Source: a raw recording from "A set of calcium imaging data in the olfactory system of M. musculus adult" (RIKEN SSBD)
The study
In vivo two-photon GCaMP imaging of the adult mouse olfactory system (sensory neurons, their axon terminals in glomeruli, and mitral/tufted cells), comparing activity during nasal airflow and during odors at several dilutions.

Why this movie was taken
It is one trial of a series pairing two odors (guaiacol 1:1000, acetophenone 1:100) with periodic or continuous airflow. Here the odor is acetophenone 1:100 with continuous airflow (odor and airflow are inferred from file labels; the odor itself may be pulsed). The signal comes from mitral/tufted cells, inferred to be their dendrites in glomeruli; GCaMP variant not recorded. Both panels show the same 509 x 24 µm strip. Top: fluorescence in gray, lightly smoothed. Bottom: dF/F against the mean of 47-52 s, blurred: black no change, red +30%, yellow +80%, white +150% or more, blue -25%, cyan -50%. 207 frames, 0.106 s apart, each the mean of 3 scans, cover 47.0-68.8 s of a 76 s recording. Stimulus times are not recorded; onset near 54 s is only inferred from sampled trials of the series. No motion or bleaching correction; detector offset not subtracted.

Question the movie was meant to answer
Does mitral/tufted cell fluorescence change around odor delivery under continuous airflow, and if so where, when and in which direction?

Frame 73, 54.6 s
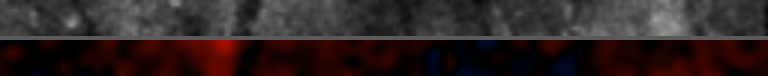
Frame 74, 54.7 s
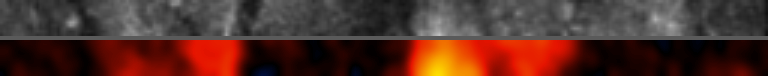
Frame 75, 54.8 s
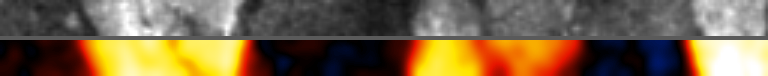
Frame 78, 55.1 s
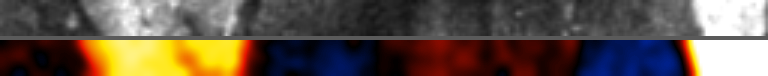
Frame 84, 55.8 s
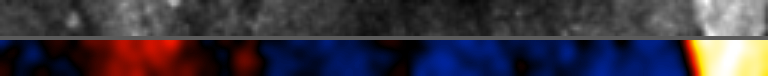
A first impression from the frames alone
Mid-strip tufts respond to one odor pulse only, then fail completely while end tufts follow the train. Frames: both mid-strip halves rise to about 75% and 47% by 54.8 s, fall to about 10% by 55.1 s and lie below rest by 55.7-55.8 s, with no later bout. End tufts keep firing every 0.6 s to 60.6 s. Extrapolating that spacing backwards puts the second pulse near 55.1 s, so mid-strip failure is essentially complete after the first pulse. The notes report that the same tufts follow about ten pulses of guaiacol, so they can follow the rhythm. Inference: an odor-specific fast shutoff, such as sensory neuron depolarization block, strong presynaptic GABA-B inhibition or lateral inhibition from the other active glomeruli, seems more likely than the gradual decrement seen at the end.

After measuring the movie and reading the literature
One odor pulse, then silence, in one patch
In all three acetophenone trials a mid-strip patch of one mouse's olfactory bulb responded to the first odor pulse only, and in the one trial with rhythmic airflow it also stopped responding to air for the remaining eight seconds filmed, although it followed every pulse of weaker guaiacol; the cause was not tested.

Cause first: no test of mechanism could be run, because the files hold no sensory axon signal for this field, no odor trace and no dilution series. What follows separates what is seen from what is inferred.

Seen. Mitral and tufted dendrites in the middle of this strip answer acetophenone once, in 3 of 3 acetophenone movies, and follow the whole train in 3 of 3 guaiacol movies. In the main movie the two halves rise to +72% and +48%, return to baseline by 55.3-55.4 s and sink to about -20%, while the end keeps bursting to 60.6 s. When the second response is due there is no upward step in the region as a whole in any acetophenone movie, and at most 0.02 in any 10-µm block; guaiacol gives 0.55-0.70 for the region. A ripple of at most 4% of the guaiacol rhythm remains and may be background, although its phase does not match exactly. Averaging, blur and excerpting could not produce this, but the excerpt hides recovery.

Two details of the first reading fail. The second pulse is due near 55.5 s, not 55.1 s. The first transient decays no faster than one guaiacol pulse. The event is a failure to respond again.

In the one periodic acetophenone movie, plain airflow drives this region before the odor. From 61.2 to 68.8 s its rhythm is about 1% of that, while three weakly affected regions keep theirs; after guaiacol it returns fully. Within that movie, all ten strongly excited bins lose at least 89% of their rhythm.

Inferred. Silencing of the sensory neurons, by depolarization block or adaptation, explains loss of both odor and airflow drive. I give it 60%. Inhibition or shutdown within the bulb is 18%, receptor antagonism 10% and lateral inhibition 9%. Several results count against a simple overdrive rule. The region's guaiacol response is as large but harmless. The strip's end follows about eight acetophenone pulses and still goes silent afterwards. Under guaiacol, region B also loses part of its rhythm. Odor and concentration are confounded.

The record reports none of this; the probable source, Iwata et al. 2017, could not be opened and may plot it. The nearest opened paper, PMC8059884, shows inhalation-linked glutamate input adapting strongly at high concentration. PMC7198493 shows burst-then-silence, including mechanical responses, in mutant sensory neurons. What remains new is the single response and the local loss of airflow rhythm after odor, the latter from one movie. This is a new case of a known kind.

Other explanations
1. Presynaptic GABA-B, intraglomerular inhibition or shutdown intrinsic to mitral/tufted cells: 18%. For: bulb output can adapt while axon input stays stable (PMC8474650). Against: the same region shows no shutdown under an equally large guaiacol response (3 of 3); silence lasts to the end of the clip, about 8 s after the train. Not directly tested.

2. Lateral inhibition from other active glomeruli: 9%. For: acetophenone may drive glomeruli outside the strip. Against: B and F are strongly active under guaiacol too while D follows; silence outlasts odor while A, C and E keep their rhythm. F is clipped for both odors, so its drive cannot be matched exactly.

3. Lingering acetophenone acting as receptor antagonist or inverse agonist: 10%. Not tested. As a sustained agonist it merges with the main explanation.

4. A different odor pulse structure in the first second: 2%. F, A and C show the 0.6 s train in the same frames.

5. Artefact of movement, bleaching, averaging, projection or display: 1%. Averaging three scans (0.106 s) cannot hide a response that in guaiacol lasts 3-4 frames at 0.7-1.2. Blur and ROI averaging do not create it, since it holds in each of eight blocks in 3 of 3 movies. The excerpt ends at 68.8 s, so recovery is not seen. Undefined detector offset makes percentages, not the pattern, uncertain.

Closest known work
Nearest opened: PMC8059884 (passages). Glutamate onto mitral/tufted dendrites in vivo follows inhalations at low concentration and becomes highly adapting at 10x; mitral/tufted suppression often accompanies a glutamate drop, attributed among other causes to sensory adaptation. Same: loss of pulse following and suppression with a strong odor. Left as new: only one response, and glomerulus-specific loss of the airflow rhythm after the odor (seen in 1 movie).

- PMC7198493 (opened passages): sensory neurons lacking OMP burst, then are silenced on repeated odor or mechanical pulses, by inactivation through depolarization. Same: burst then silence, including mechanical responses. Differs: slices, mutant; heterozygous cells were not silenced by repeated odor pulses.
- Lecoq 2009, PMC6666444 (could not be opened; known only from title and citations): peripheral adaptation codes for high odor concentration in glomeruli. Possibly the direct precedent.
- PMC11908152 (opened passages): non-monotonic mitral/tufted glomeruli, more so when sensitive; attributed to inhibition and stated not to be rapid adaptation.
- PMC8474650 (opened passages): bulb output adapts over repeated 3 s odors with stable input; supports a rival.
- PMC5890244 (opened passages): M72 mitral/tufted cells give an early transient to the strongest ligand; our region's receptor is unknown.

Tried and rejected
- Second pulse at 55.1 s: rejected using the same region's guaiacol timing.
- Abnormally fast shutoff of the first transient: rejected.
- "Loss tracks how strongly a region was excited" as a general rule: narrowed. It holds within acetophenone movie 27 (rank correlation of peak with rhythm retained -0.66) but large guaiacol responses in D cause no loss, although the correlation there is -0.51 because of B and F. Adjacent bins are not independent, so P values are not used.
- B and F lateral inhibition as sufficient cause: disfavoured.
- Airflow blocked or odor train absent: rejected.
- Earliest onset as proof of affinity: below frame interval and not seen in trial 27.
- A small spot at px 515-525 that looked spared in the kymograph: it too falls to -0.18, -0.20 and -0.36, so it is no exception.
- Late event in movie 29 at about 73 s: unexplained, not used.

